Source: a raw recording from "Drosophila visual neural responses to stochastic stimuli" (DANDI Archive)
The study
The authors alter ion channel expression in single cell types of the fly motion-detection circuit and ask how the timing of excitatory and inhibitory inputs relates to the speed tuning of motion detection. T4 cells (light edges) receive excitation from Mi1 and Tm3 and inhibition from Mi4 and CT1.

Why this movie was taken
It is a control recording (Mi4_GC6f, female, no manipulation listed); the collection also holds flies with cacophony calcium channel RNAi in Mi4. Mi4 neurons in the optic lobe of a living Drosophila express GCaMP6f (brighter when calcium rises), imaged by two-photon at 930 nm. One grey fluorescence panel. Visual stimuli were used in the session, but what was shown during this clip is not stored. The clip is an excerpt (raw frames 6765-7544 of 11369), 4 raw frames averaged per frame, about 0.31 s apart, 0 to 59.69 s, assuming the stated 13 Hz (the series header says 3 Hz). Smoothed by 1 px, fixed contrast, enlarged 2x; scale unknown, possibly rotated or mirrored. Frames appear already motion-corrected, which can leave black margins and jumps; horizontal stripes or uniform flicker are probably stray stimulus light. No bleaching correction.

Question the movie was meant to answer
Does Mi4 calcium fluorescence change over time during the session, and if so where and how fast?

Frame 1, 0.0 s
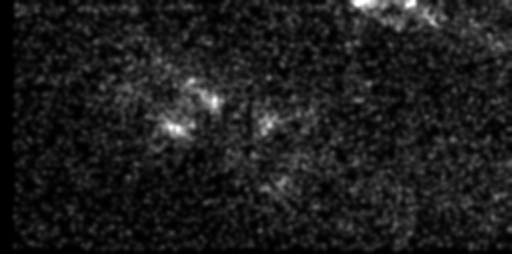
Mi4 neurons are columnar cells of the medulla, about one per column, so each reports light from a small patch of visual space. From other work, they depolarise to brightening in a fairly slow, sustained way and release GABA onto T4 dendrites in layer M10. That inhibition reaches T4 from one side, while Mi1 and Tm3 excite its centre, and the relative timing of these inputs helps set which direction and speed T4 prefers. Calcium entering Mi4 through voltage-gated channels, cacophony among them, should drive this release, and GCaMP6f reports it with a decay of a few hundred milliseconds. This unmanipulated fly shows what Mi4 calcium does with its normal channels.

At the start, GCaMP6f signal is concentrated in a few separate patches: two neighbouring bright ones, a weaker one beside them and a fainter one further off. These are probably arbors or terminals of individual Mi4 columns, with the rest of the neuropil near the noise level. A much brighter strip at the tissue edge may be another Mi4 layer or denser labelling. One frame cannot separate high calcium from high expression or better focus, so the patches are a baseline; only rises and falls in place would indicate activity.

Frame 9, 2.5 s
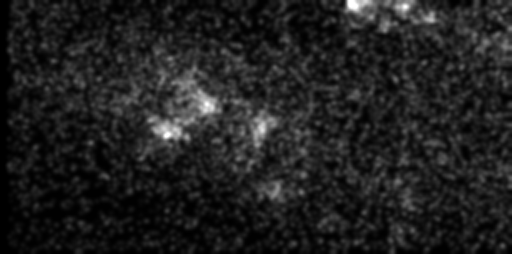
The Mi4 neurons hold roughly steady signal until about 1.8 s and then brighten together, the first possible calcium rise of the clip. From 1.8 to 2.5 s the weaker arbor gains about 70%, the upper bright arbor about a third and the edge strip about 30%, and the fainter arbor further off also strengthens. Before that the four arbors only flicker about a constant level and keep their arrangement, which supports reading them as fixed Mi4 processes.

That standing signal outlasts GCaMP6f's decay of a few hundred milliseconds, so it is not the tail of one brief calcium entry. It is probably resting fluorescence, perhaps with some tonic calcium, which would suit a neuron that other work describes as responding in a sustained way. A rise shared by several columns and the edge strip could come from visual drive reaching all of them, from arousal, or from a focus change. Haze in the surrounding neuropil also thickens in the last frame, but by much less than the arbors gain, so added light alone does not account for it. Two frames cannot yet show whether the rise lasts.

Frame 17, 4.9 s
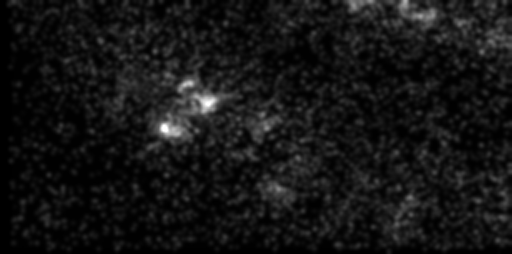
The bright pair of Mi4 arbors stays raised after the shared brightening at 2.5 s, while the weaker arbor gives its increase back. The upper arbor averages about a third more signal from 2.5 to 4.9 s than in the first two seconds, its side spot gains about as much, and the lower arbor gains nearly a fifth. The weaker arbor has lost some 40% of its peak by 3.7 to 4.0 s, partly recovers at 4.6 s and is dim at 4.9 s. The edge strip falls with it.

Because one pair of arbors keeps its gain while another loses it, neither a change of light nor one shared decay explains both. A sustained rise suits Mi4: other work finds that it responds to light in a low-pass way, with little decay [PMC7069908], and calcium held up for over 2 s needs continued entry, since GCaMP6f itself would fade within a second. Neighbouring columns sample different patches of visual space, so they could diverge like this. Tissue moving in depth is the main alternative. The side spot's changes in sharpness do not decide it, because at this light level photon noise alone makes a small varicosity look crisp in one frame and diffuse in the next.

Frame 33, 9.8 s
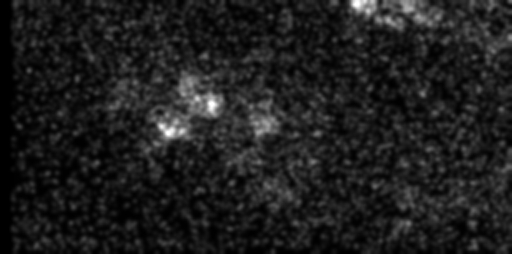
The two groups of Mi4 processes now change separately: the bright pair loses its raised signal, then the weaker arbor gives a strong rise of its own. The upper arbor falls by over a third between 4.9 and 6.2 s and stays low until 9.5 s, while the lower one falls less. The weaker arbor is low from 5 to 7.4 s, then more than doubles by 8.3 s, is still high at 8.9 s, drops by half at 9.5 s and is partly back at 9.8 s. A rise within about a second that lasts several frames is what GCaMP6f should report if that column depolarised and its calcium channels stayed open.

The upper arbor does not rise with it and recovers only at 9.8 s, so gain or stray light cannot explain the change. The near part of the edge strip, however, brightens by about 60% at the same moments. If that strip is another Mi4 layer, the same cells could carry the signal in both places, or one stimulus could reach both. But the tissue also shifts slightly at 8.0 to 8.3 s, so a small change in depth could have helped. Calcium entry is likely here, though unproven because the stimulus is unknown.

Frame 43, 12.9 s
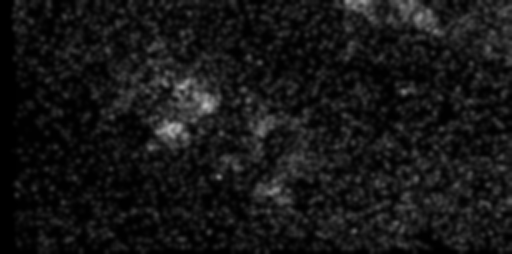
The weaker Mi4 arbor loses its signal gradually, completing the possible response seen at 9.8 s. It is strong at 10.5 s, then flickers downward over more than two seconds, still well above its earlier low level at 11.1 and 11.7 s, and is near that level by 12.9 s. The edge strip declines along the same course. A fall this slow is not set by GCaMP6f's decay of a few hundred milliseconds; if it is calcium, entry into the cell eased gradually as the column's depolarisation subsided.

The bright pair follows a different time course. The upper arbor jumps at 9.8 to 10.2 s, settles about 15 to 20% lower and holds until 12.6 s, and the lower arbor holds too, which argues against a loss of light. The more distant arbor brightens at 10.5 s with the weaker one and again, for one frame, at 12.3 s. Both bright arbors then dim at 12.9 s, when the weaker one and the strip are also low. One such frame cannot separate focus from a shared fall in calcium.

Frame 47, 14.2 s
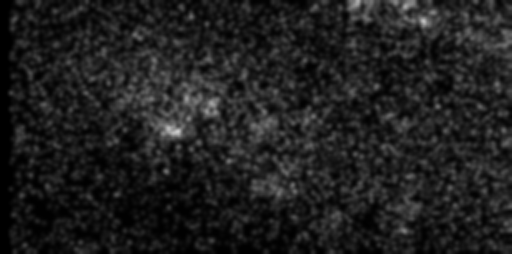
All the Mi4 arbors now sit at a shared low. The dimming at 12.9 s was not a single-frame drop: the upper arbor falls by almost half from its 12.6 s level by 13.8 s, the lower one by over a quarter, and the weaker arbor reaches its lowest level so far at 13.8 s. By 14.2 s none has clearly recovered. The edge strip is low throughout.

A loss over about a second is slow enough for GCaMP6f to follow, so easing calcium entry in several columns at once, from a dimmer scene or a change in the fly's state, could produce it. The excitation light has not failed, because the background rises across the tissue by 14.2 s while the arbors stay low. That haze is probably added stray light, and it lowers the contrast of the upper arbor, which makes it look more diffuse than its signal alone would. The tissue moving out of focus would also dim every arbor together and remains the plain alternative. The more distant arbor is a little weaker than at 12.9 s, so its brief brightening at 12.3 s did not last.

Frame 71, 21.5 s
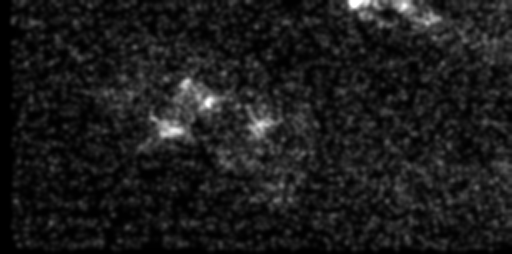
The weaker Mi4 arbor rises twice, and the edge strip and the more distant arbor rise with it while the bright pair does not. From a low at 15.4 s the weaker arbor climbs to more than double by 17.2 s, falls by about half by 19.1 s, doubles again at 20.0 s and stays high to 21.5 s. The strip follows each step, and the distant arbor brightens at 16.9 s, fades at 19.1 to 19.7 s and returns at 20.3 s, though it is weak again at 21.5 s.

Shared visual drive, or the same Mi4 cells having branches in both layers, would raise calcium in these places together, and rises lasting one to two seconds suit a sustained neuron. A tilt that brings only this part of the tissue into focus would look similar. The fine radiating processes seen at 21.5 s do not favour focus, because photon noise alone can give an arbor such a ragged outline in one frame.

The bright pair recovers briefly at 14.5 to 15.1 s, dips again until about 17.5 s, and then holds a moderate level. It was therefore low while the weaker arbor made its first climb, which speaks against a gain change. The 8.3 to 10.5 s rise now has a counterpart in the same places.

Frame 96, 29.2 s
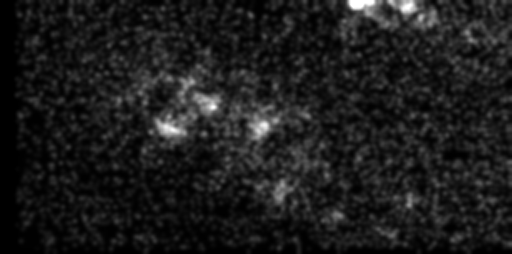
The weaker Mi4 arbor falls slowly and then rises abruptly, with the edge strip following both. It declines from 21.5 s to a low around 24.9 s, then nearly doubles between 25.8 and 26.2 s and stays raised to 29.2 s, when it is strongest. GCaMP6f can rise that fast, so calcium entering as the column depolarised would fit the onset, and the three-second fall would mean entry easing gradually. The distant arbor strengthens over the same seconds.

The bright pair moves the other way. It holds its level through the weaker arbor's low, then both dim between 26.8 and 27.7 s, just as the weaker one is bright, and recover by 29.2 s. A uniform change of light cannot do this. Separate activity in different columns could, and so could a tilt that brings one part of the tissue into focus as another leaves it. The margins widen at the abrupt onset and stay wide, so the tissue was displaced while the weaker arbor was bright, which keeps movement a real possibility. A fly's own movement could also change Mi4 activity and shift the brain at once, so displacement does not by itself rule out calcium.

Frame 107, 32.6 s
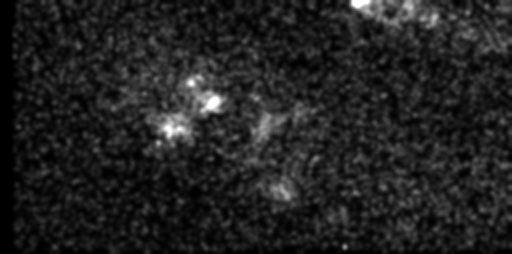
The weaker Mi4 arbor now holds a sustained raised signal, with the bright pair rising on top of it. Since 26.2 s the weaker arbor has stayed well above its earlier low. It flickers between 29.2 and 32.6 s, peaks again at 31.4 to 31.7 s and is still raised at the end, only somewhat weaker. The edge strip stays strong throughout and the distant arbor is at its brightest. More than six seconds at this level needs continued calcium entry if calcium is the cause, as a neuron that keeps responding while its drive lasts would show; a stable shift of the tissue into better focus would also last.

The upper arbor brightens in two steps, at 31.4 to 31.7 s and, after a dip at 32.0 s, to its highest level so far at 32.6 s, half as strong again as around 29 to 30 s. The lower arbor strengthens by some 10 to 20% too. Brief calcium entry in these columns fits such steps, but one frame cannot show a decay. The tiny spot between the bright arbors at 31.4 and 32.0 s and the changing outline of the weaker arbor are no larger than the photon noise, so they are poor evidence for a new focal plane.

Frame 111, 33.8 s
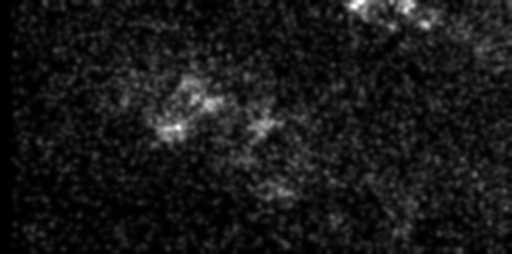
The upper Mi4 arbor gives the clip's most calcium-like transient. After its peak at 32.6 s its signal falls at every step, to about half of the rise in roughly 0.5 s and back to its usual level by 33.8 s. In other neurons GCaMP6f loses half its signal in about 0.15 to 0.55 s [PMC8365335], so calcium channels that opened briefly and then closed would be reported much like this.

The lower arbor also eases, but by far less, with a bump at 33.5 s, and the weaker arbor keeps its raised level with only flicker, so the decline is not a loss of light. The edge strip weakens slightly. The faint bridge and arch that seem to join the side spot to the arbor are within what photon noise produces around a fixed pair of spots, so they do not show that the focal plane slid. A brief change in depth could still dim one small arbor more than its neighbours, and this is a single event without a known stimulus. Calcium in one column is the better reading, not a secure one.

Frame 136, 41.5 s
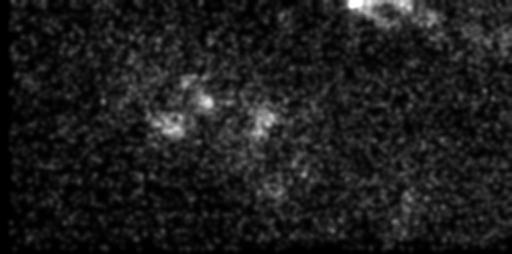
The Mi4 processes go through a shared low and then recover, with the weaker arbor leading. Its long raised phase ends at 34.2 s, when it loses over a third of its signal within about 0.3 s. It stays mostly low until 36.6 s and more than doubles between then and 38.2 s. The bright pair touches a low at 36.3 s and jumps up only at 38.5 s, just after the weaker arbor has peaked, with the upper arbor staying high to 39.1 s. The edge strip follows the weaker arbor throughout.

After 39.1 s the groups separate again. The weaker arbor dips at 39.4 to 39.7 s, then holds its strongest sustained level from 40.0 to 41.5 s, and the distant arbor is bright with it until 41.2 s. The upper arbor meanwhile falls back to its usual signal. Calcium entry that lasts in one set of columns and is brief in another would give this pattern, through local visual drive or connected branches of the same cells. A shared change in depth could explain the low at 36.3 s, when both bright arbors lose signal for one or two frames. It explains less well why only some arbors keep the gain after 40 s.

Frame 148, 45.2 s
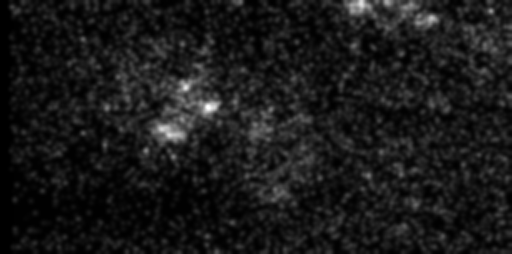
The weaker Mi4 arbor leaves its raised state in two steps. It holds its signal to 42.2 s, loses nearly a third by 42.5 s, stays at that middle level until about 44.9 s and drops again at 45.2 s. Each step takes only about 0.3 s, fast enough for GCaMP6f to be following calcium channels as they close, and the plateau between them would mean that reduced entry continued. The edge strip also falls after 42.2 s and stays lower, with brief recoveries.

The bright pair changes at other times. The upper arbor brightens by about a quarter at 42.2 to 42.5 s, just as the weaker one falls, sinks to a low at 44.3 s and recovers by 44.9 s, while the lower one varies little. Light was therefore not lost everywhere. The lower margin is narrow at 45.2 s, as in earlier lows of the weaker arbor, so displacement of the tissue may add to its last drop. The bridge between the upper arbor and its side spot at 43.4 s is too faint to distinguish from noise. Calcium falling in the column of the weaker arbor and a change of depth both remain possible, with the steps favouring calcium a little.

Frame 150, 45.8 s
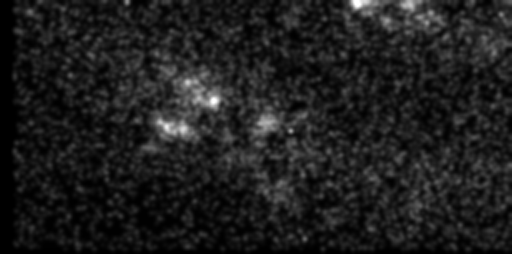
The weaker Mi4 arbor regains signal, rising by about 60% over these 0.6 s, while the bright pair is essentially unchanged. GCaMP6f can report calcium entry this quickly, so its column may be depolarising again. The edge strip dips and then ends slightly stronger, so it supports the rise only weakly this time.

The upper arbor's signal stays within a few percent across the three frames, and the lower arbor's falls only slightly. Their apparent spreading and re-forming is therefore a redistribution of few photons rather than calcium falling and rising, and it need not mean that they moved out of focus. The margins do widen a little, as in earlier recoveries of the weaker arbor, so a small displacement that favours its focus is still possible. Two frames of rise cannot show a sustained response.

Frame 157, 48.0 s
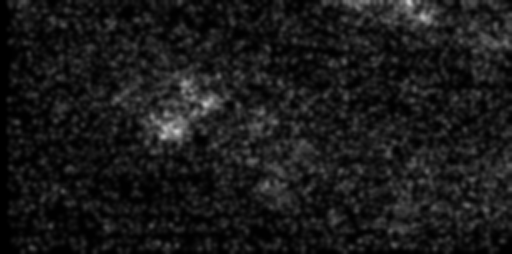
The upper Mi4 arbor ends a mild raised phase abruptly, and the weaker arbor fades more slowly. The upper arbor and its side spot are strongest at 46.2 s and have lost about a third of their signal by 46.8 s, after which the arbor stays near that lower level to 48.0 s. The lower arbor does not fall and is even stronger at 46.8 s, so light was not lost everywhere. Calcium channels closing in the upper arbor's column would fit, since GCaMP6f decays over a few hundred milliseconds, and the side spot fading along with the arbor suggests that it belongs to the same cell.

The weaker arbor does not build on its recovery at 45.8 s. It flickers between moderate and low, and by 48.0 s has lost over half its signal. The edge strip weakens too as the margins narrow, so this pair again declines with a change in tissue position. The distant arbor varies without a clear trend and ends weak. The soft outlines at 47.7 s are no more irregular than photon noise makes them. Column-specific calcium changes are plausible, but neither fall can be tied to a stimulus.

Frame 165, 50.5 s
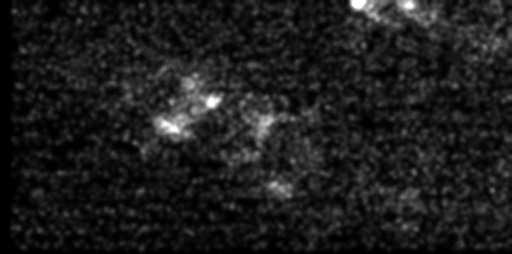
The Mi4 arbors all brighten over the last second or so, with the weaker arbor gaining most. It flickers up at 48.3 s, is low at 48.9 to 49.2 s, then rises steeply at 49.5 s and is some 70% stronger by 50.5 s. The edge strip and the distant arbor strengthen as well.

The bright pair joins in. The upper arbor is low at 49.2 s and climbs unevenly to well above its usual level at 50.5 s, and the lower arbor gains about 40% from its low at 48.9 s. So this rise is not private to one column. Visual drive reaching several columns, or a change in the fly's state, could raise calcium in all of them; other work finds that Mi4 depolarises to brightening [PMC8891015], so a brighter scene is one candidate. The tissue coming into better focus is the other, and the side margin is somewhat wider than at 48.0 s. The sharp spot and narrow streak at 48.9 s are within photon noise, so they do not show the plane shifting back and forth.

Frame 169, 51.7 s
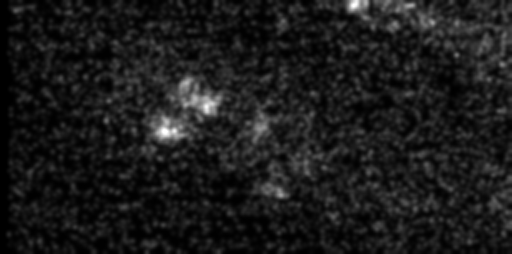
The weaker Mi4 arbor loses the signal it had built up by 50.5 s, while the bright pair keeps its own. The weaker arbor drops by about 40% within 0.6 s and then stays there to 51.7 s, and the edge strip and the distant arbor fall over the same frames. That is fast enough for GCaMP6f to be following calcium channels as they close.

The upper arbor stays near its raised level throughout, and the lower one dips at 51.1 s and returns, so light was not lost everywhere. The shared rise at 50.5 s therefore splits again: one set of Mi4 processes ends it within a second, while the other sustains it. Columns viewing different parts of a changing scene could differ in this way. The lower and side margins narrow by 51.7 s, as in earlier falls of the weaker arbor, so a displacement that takes that group out of focus could contribute. The changing outlines of the pair are within photon noise and do not by themselves show a new focal plane.

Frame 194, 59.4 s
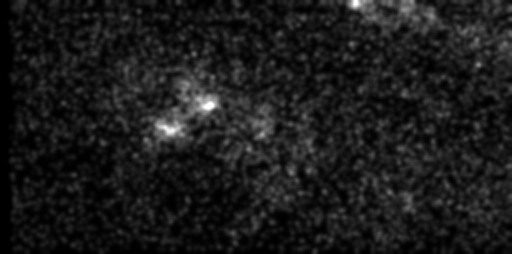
The two groups of Mi4 processes again run separate courses. The weaker arbor rises once more at 52.3 to 52.9 s, loses over a third of its signal by 53.5 s and sinks to its longest low of the clip, close to background from 55 to 57.5 s, before a partial return at 58.2 to 58.8 s. The edge strip follows it in both directions. If this is calcium, entry nearly stopped in that group for several seconds.

The lower arbor does not share the low; it keeps its usual signal and ends slightly higher. The upper arbor weakens at 53.8 to 54.2 s and again at 56.3 s, then climbs through 56.6 to 58.8 s to nearly double and stays high at 59.4 s. A steady rise over two seconds that is much weaker in its neighbour suits sustained calcium entry in one column, though a slow drift in depth could favour one small arbor. At 55.4 s the lower margin is wide while the weaker arbor and strip are dim, so tissue position does not always predict their brightness.

Across the minute, both groups have risen and fallen repeatedly in the same places. That is what intermittent visual drive would give, but without the stimulus record the drive stays a guess.

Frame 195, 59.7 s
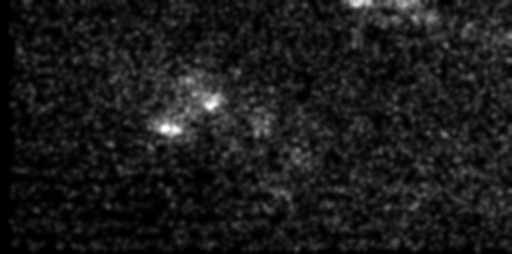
The Mi4 neurons show no calcium event in this last 0.3 s. Every arbor's signal changes by no more than its usual frame-to-frame flicker, and the lower arbor's two adjoining spots are a noise-level change of outline. The upper arbor remains at the raised level it reached by 58.8 s, so if calcium is high in that column it has now stayed high for about a second. The weaker arbor stays at its partial recovery, below the brighter state of 52.9 s, and the distant arbor is barely above the noise.

The clip therefore ends with the bright pair at or slightly above its starting level, so neither bleaching nor a lasting fall in calcium has occurred there. That does not mean Mi4 was silent in between: both groups of arbors changed over seconds, and only the stimulus timing and a calcium-insensitive marker could say which changes were responses.

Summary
Mi4 neurons are medulla columnar cells that, from other work, depolarise to brightening in a sustained way and release GABA onto T4 dendrites. Calcium entering through voltage-gated channels should drive that release, and GCaMP6f reports it. Over the minute the Mi4 processes behaved as two groups. The weaker arbor, the near part of the edge strip and, less closely, the distant arbor rose and fell together; the two bright arbors formed the other group and followed the first only loosely.

The weaker arbor was raised at about 2.2-3.4, 8.0-10.5 (declining to 12.9), 16.6-18, 20-22.5, 26.2-33.8, 37.8-42.2, 49.5-50.8 and 52.3-52.9 s, and lowest at 55-57.5 s. Between its low and high states its signal doubled, as did the strip's. The upper bright arbor was raised at 2.2-5.5, 31.4-33.2, 38.5-39.1, 50.5-52 and from about 58 s, and low at 13-14.5 and 36.3 s; the lower one varied less. There was no bleaching trend, and the bright pair ended near its starting level.

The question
The movie answers most of where and how fast, and only partly why. Mi4 fluorescence changes most in the weaker arbor and near edge strip, about two-fold, with onsets of 0.3 to 1.5 s and raised phases of about one to seven seconds. If the header's 3 Hz is right, these times are about four times longer.

Several findings favour calcium. The weaker arbor and the near strip double in place, with almost the same outline and size, while other Mi4 patches in the same field, including one beside the strip, barely change. In another control fly, Mi4 arbors brighten for several seconds in more than one layer with little displacement. The upper arbor's fall after 32.6 s takes about as long as GCaMP6f's decay. Changes of outline between single frames are about what photon noise would give, so they are not evidence of a moving focal plane.

Movement is still not excluded. The weaker group tends to be bright when the tissue is displaced, and position accounts for up to about two-fifths of its slow variation. But among frames with the tissue in nearly the same place it varies almost as much. Depth was not recorded and the stimulus is unknown, so calcium is probable for the larger changes, not proven.

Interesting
First, the weaker arbor and the near edge strip change together within 0.3 s, and averaging the whole clip reveals a thin neurite running between them. They are probably arbors of the same Mi4 cell, or a few neighbouring ones, in two medulla layers, as seen in a more densely labelled control fly where neurites join separate Mi4 layers. I am fairly confident of the link and less sure that it is one cell; single-cell labelling would tell.

Second, raised phases lasting up to seven seconds far outlast GCaMP6f. They could be sustained responses to light, since Mi4 is a low-pass cell in other work [PMC7069908], or changes in the fly's state. Timed flashes and darkness, with behaviour tracked, would separate these; a calcium-insensitive red protein would test for movement.

Third, neighbouring arbors often disagree: the bright pair dimmed around 27 s while the weaker arbor was bright, and held steady at 51 s as it fell. Separate patches of visual space, or a tilt of the tissue, could cause this. Mapping each arbor's receptive field while imaging a volume would decide.

